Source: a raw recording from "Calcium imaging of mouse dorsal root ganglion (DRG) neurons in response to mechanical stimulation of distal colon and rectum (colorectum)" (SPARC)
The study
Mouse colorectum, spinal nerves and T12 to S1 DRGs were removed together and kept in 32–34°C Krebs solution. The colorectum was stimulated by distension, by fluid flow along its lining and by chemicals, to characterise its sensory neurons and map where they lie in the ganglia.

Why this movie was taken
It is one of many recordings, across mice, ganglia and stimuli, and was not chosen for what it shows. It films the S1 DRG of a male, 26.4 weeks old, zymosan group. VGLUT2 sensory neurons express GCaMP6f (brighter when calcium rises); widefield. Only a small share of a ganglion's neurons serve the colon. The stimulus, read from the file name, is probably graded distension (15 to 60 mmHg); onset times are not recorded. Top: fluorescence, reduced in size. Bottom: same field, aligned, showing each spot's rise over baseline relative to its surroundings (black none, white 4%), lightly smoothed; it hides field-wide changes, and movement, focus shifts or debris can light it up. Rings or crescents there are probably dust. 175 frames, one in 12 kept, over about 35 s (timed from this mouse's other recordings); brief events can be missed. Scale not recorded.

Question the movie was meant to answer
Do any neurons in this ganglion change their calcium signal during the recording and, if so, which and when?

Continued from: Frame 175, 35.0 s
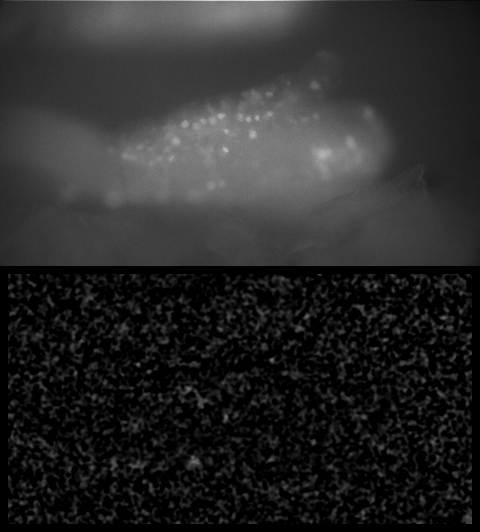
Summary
S1 sensory neurons carry spikes from peripheral endings past their somata toward the spinal cord. When spikes invade a soma, calcium enters through voltage-gated channels and GCaMP6f brightens, then fades as pumps and buffers clear the calcium. Here the ganglion began quiet. One small neuron in the cell-rich margin fired in two bouts between about 3.8 and 7 s, then fell silent. From about 13 s movement dominated: the ganglion was jolted near 13.5, 19.7 and 26.1 s, by roughly half to nearly a full soma's width. Each jolt was followed by a hold of 4.5 to 5 s, ending near 18.1, 24.4 and 31.1 s; in the second and third the tissue swung to the opposite side. The holds grew stronger in turn. The same schedule appears in other distension recordings of this mouse and not during fluid flow, so it probably marks the pressure steps. The rim soma, somata opposite the cell-rich row and several small somata rose by 2 to 7% with the holds, while cell-rich-row somata dimmed by about 5%, so tilt and refocusing explain these changes better than firing.

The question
Yes, but for one neuron only. A small soma in the cell-rich margin, touching a brighter one, changed its calcium: its signal appeared at 3.8 s, peaked about 7% above baseline at 5.0 to 5.2 s, dipped by 6.2 s, returned to about 6% at 6.6 s and was near baseline by about 8 s. Its neighbour did not change, each fall took about half a second to halve, and the first bout came while the tissue was still. It stayed silent through the three large displacements, so it was not a sustained stretch response. The rim, paired and nerve-end somata do brighten in the raw fluorescence, but together with each hold, and they dim in a recording focused at another depth, so they are not credited. The opposite-margin soma still weakly raised at 35.0 s is probably focus drift. Onset times are not recorded; if the jolts mark steps, no distension-locked calcium response can be separated from motion.

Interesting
1. The early neuron's bouts, without companions, look like ongoing activity, and the same soma fired a similar double bout in a fluid-flow recording. I am confident it fired. Whether it serves the colon, and whether zymosan sensitised it, is a guess. Its second bout coincides with a slight jerk near 6.6 s that could be a first, weak pressure step. Recordings without any stimulus, and from control mice, would test for spontaneous firing.

2. The ganglion itself may record the stimulus. Three jolts about 6.4 s apart, with holds near 5 s, resemble the 5 s steps of 15, 30, 45 and 60 mmHg used on this type of preparation (PMC6513768), the largest three probably being visible. I am fairly confident of the link, not of how force reaches the ganglion. A simultaneous pressure trace would settle the timing, and clamping the nerve mechanically would show whether the colon pulls through it.

3. Distension displaces the ganglion in a way that imitates graded, slowly adapting afferents: the rim soma climbs a staircase with each hold. Its reversal at another focal depth exposes the artefact, though a small true response could hide beneath it. Imaging several depths and pairing GCaMP with a calcium-insensitive marker would separate the two.

